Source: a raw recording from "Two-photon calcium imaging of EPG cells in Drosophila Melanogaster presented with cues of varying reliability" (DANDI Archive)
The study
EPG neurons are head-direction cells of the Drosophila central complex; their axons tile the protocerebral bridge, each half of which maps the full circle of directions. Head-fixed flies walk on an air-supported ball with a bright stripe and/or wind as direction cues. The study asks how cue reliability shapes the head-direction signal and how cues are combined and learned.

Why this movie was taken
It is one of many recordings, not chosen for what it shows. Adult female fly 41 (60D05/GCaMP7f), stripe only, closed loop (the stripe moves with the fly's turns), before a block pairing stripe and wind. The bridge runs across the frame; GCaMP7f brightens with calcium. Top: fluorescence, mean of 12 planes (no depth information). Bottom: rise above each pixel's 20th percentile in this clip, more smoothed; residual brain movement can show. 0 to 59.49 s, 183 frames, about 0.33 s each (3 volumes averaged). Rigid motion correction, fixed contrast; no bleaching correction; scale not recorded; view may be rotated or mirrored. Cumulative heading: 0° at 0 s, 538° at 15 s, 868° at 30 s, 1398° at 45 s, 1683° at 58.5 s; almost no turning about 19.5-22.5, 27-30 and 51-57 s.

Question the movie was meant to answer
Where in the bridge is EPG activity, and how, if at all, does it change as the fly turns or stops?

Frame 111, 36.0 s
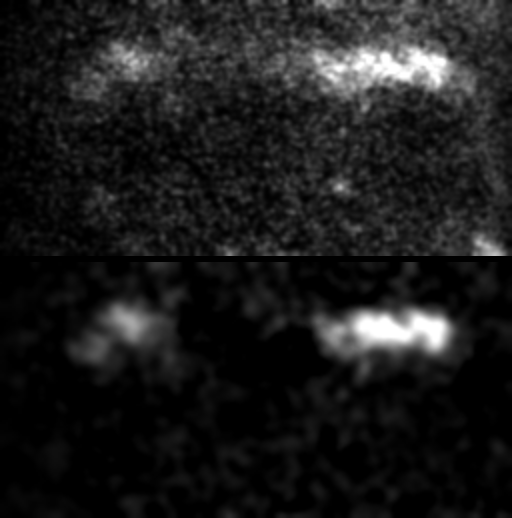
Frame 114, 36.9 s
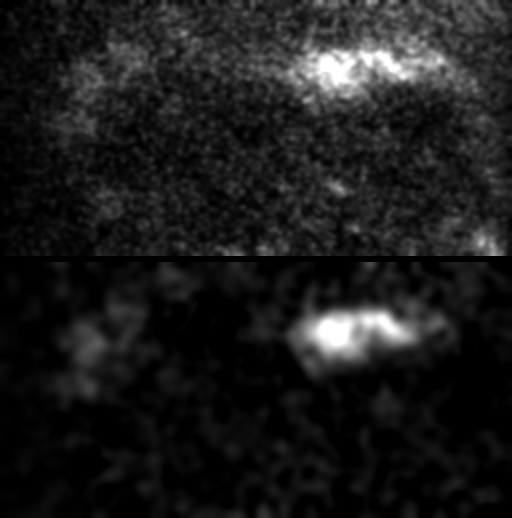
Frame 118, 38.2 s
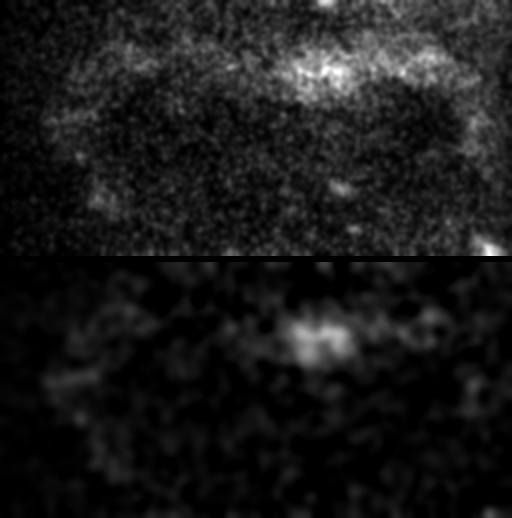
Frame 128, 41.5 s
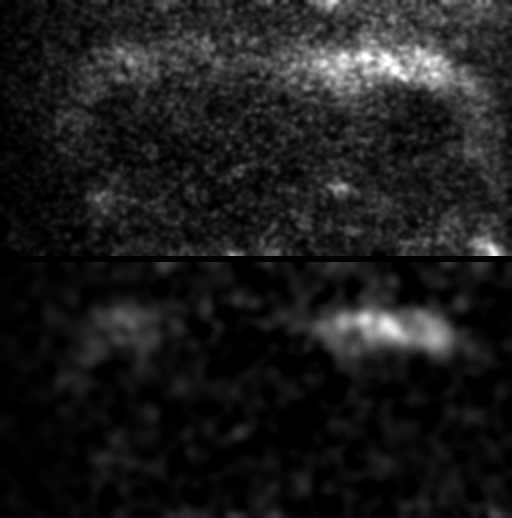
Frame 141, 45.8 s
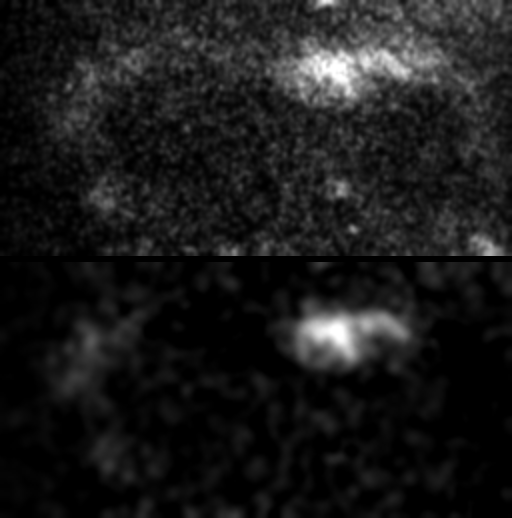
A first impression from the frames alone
EPG bump goes backward through intermediate glomeruli while the fly turns forward, ending at the right direction one lap short. Seen: from about 40.5 to 41.5 s GCaMP7f spreads outward from beside the midline into the middle glomeruli, and the other half's copy retreats the matching way. The faint outer-end patch that could have begun a forward wrap disappears. The supplied heading rises by about 130° from 39 to 40.5 s (notes). Known: PEN drive moves the bump with the turn, and a landmark can reset it. Inference: the lag approached half a circle, so a landmark correction could take either way around and overpower PEN input of opposite sign. This would be a natural shortest-path correction in closed loop, without an imposed cue jump.

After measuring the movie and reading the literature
Fly compass slid backward against recorded turn, once
Once in one fly, the activity spot that signals which way it faces slid about 120-170° against the recorded turn in two seconds and rejoined its usual alignment one lap short, although an error in the heading record could also explain it.

What cannot be tested here comes first. Heading is supplied only every 1.5 s, stripe position is absent, and three volumes are averaged per frame. The cause of the event is therefore inferred, and even its relation to the turn rests on a sparse heading record.

EPG compass neurons carry one bump of activity that appears in both halves of the protocerebral bridge. This fly turned more than four times in one direction, and the bump usually circled the bridge accordingly.

The retreat reported near 41 s is in the pixels. Bump phase falls from -1° to -160° between 39.9 and 41.8 s, in both halves. Its direction survives four normalisations and six spatial periods, though its size ranges from 120 to 170°. Frames 125-128 look like one bump at intermediate places. Simulated jumps did not imitate this in 80 runs, and simulated forward sweeps almost never came out backward after averaging and indicator decay. Motion and repeated frames do not explain it.

Supplied heading rises by 95° during the retreat. Taken at face value, the bump fell behind in a fast turn, where it was weak, and then slid back to its usual alignment, losing one lap. A pull from the stripe is the simplest cause, at about 45%.

Two results narrow the story. First, the bump was about 60-150° behind around the start of the retreat, depending on frame and assumed delay. Forward was probably shorter, so the proposed shortest-path rule is not supported. Opposition to PEN drive was not measured. Second, I tested a heading record that is wrong by one lap. With the usual short delay of 0.2-0.4 s the supplied heading fits better. With 0.65 s or more the altered one does, clearly so at 1 s and above. Delay elsewhere in the clip is best estimated at 0.33-0.65 s, so this rival stays at about 35%.

The clear sweep is one event in one of six movies; none of the five others shows it. An earlier lag in this movie ended in one or two frames and looks like a jump.

The nearest paper opened, PMC10060160, shows landmark resets in mice after an imposed shift. The source paper summarises offsets and imposes cue shifts, and the passages read do not describe this. What would be new is a natural reset running against an ongoing turn in a fly. I score it as one well-measured backward movement of the bump, with its cause and direction relative to the true turn open.

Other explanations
1. Supplied heading wrong by one lap (hidden counter-turn or unwrapping slip), about 35%. FOR: I subtracted 360° at 39-40.5 s and compared with the bump. The altered heading fits frames 117-131 better at delays of 0.65 s (RMS 59 v 66°), 1.0 s (39 v 66°) and 1.3 s (32 v 71°); a slip at 40.5-42 s fits slightly better at zero delay (65 v 76°). AGAINST: at 0.2-0.4 s the supplied heading fits best (71 v 75 and 90; 69 v 76 and 87). Bump and heading velocities in the rest of this clip correlate best at 0.33-0.65 s (0.66, 0.65), though 0.98 s is not much lower (0.59). The needed turn, -229° in 1.5 s, is unlike the rest of the clip. The paper unwraps 50 Hz ball data, then smooths. Not excluded.
2. Stripe or closed-loop fault, about 7%: stripe position is unavailable; the bump ends at its usual alignment.
3. Jump blurred into a sweep, about 6%: 0 of 80 simulated jumps passed the single-bump test, but the 15 s event does look like a jump.
4. Chance drift of a weak bump, about 5%: it stops at the usual alignment.
5. Hidden forward wrap, motion, splice or saturation, about 2%: checks.

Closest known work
Nearest opened: PMC10060160 (mouse thalamus, passages). After darkness a cue reappears shifted by 90° and the head-direction bump resets fast or slowly, with speed related to network gain. Same: landmark reset. New here, if real: the fly, no imposed shift, and motion against an ongoing turn.
PMC12321575 (source, passages): bump follows or ignores imposed 120° shifts; natural correction direction not treated in passages read.
PMC5440168 (passages): fly EPG and P-EN bumps, P-EN lagging EPG at high turn speed; bumps in both bridge halves move in parallel. No reset against a turn in passages read.
PMC9286743 (passages, model): bump velocity limits. PMC11365315 (passages, model): cue conflict and winner-take-all.
PMC5529380 and PMC11349202 (opened, keyword reads): nothing matching.
Seelig and Jayaraman 2015 and Kim et al. 2017 are recalled leads, not opened.

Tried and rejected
Forward wrap, jump and averaging artefact: rejected. Motion, repeats, saturation: rejected. Method choice: direction is robust, size is not (-120 to -170°). The 15 s reset as a second sweep: rejected as unresolved. Shortest-path rule: not supported. Wrong-heading rival: tested and NOT rejected; it fits better at delays of 0.65 s and above. A first run of that test failed with a coding error after printing the method check and was rerun.

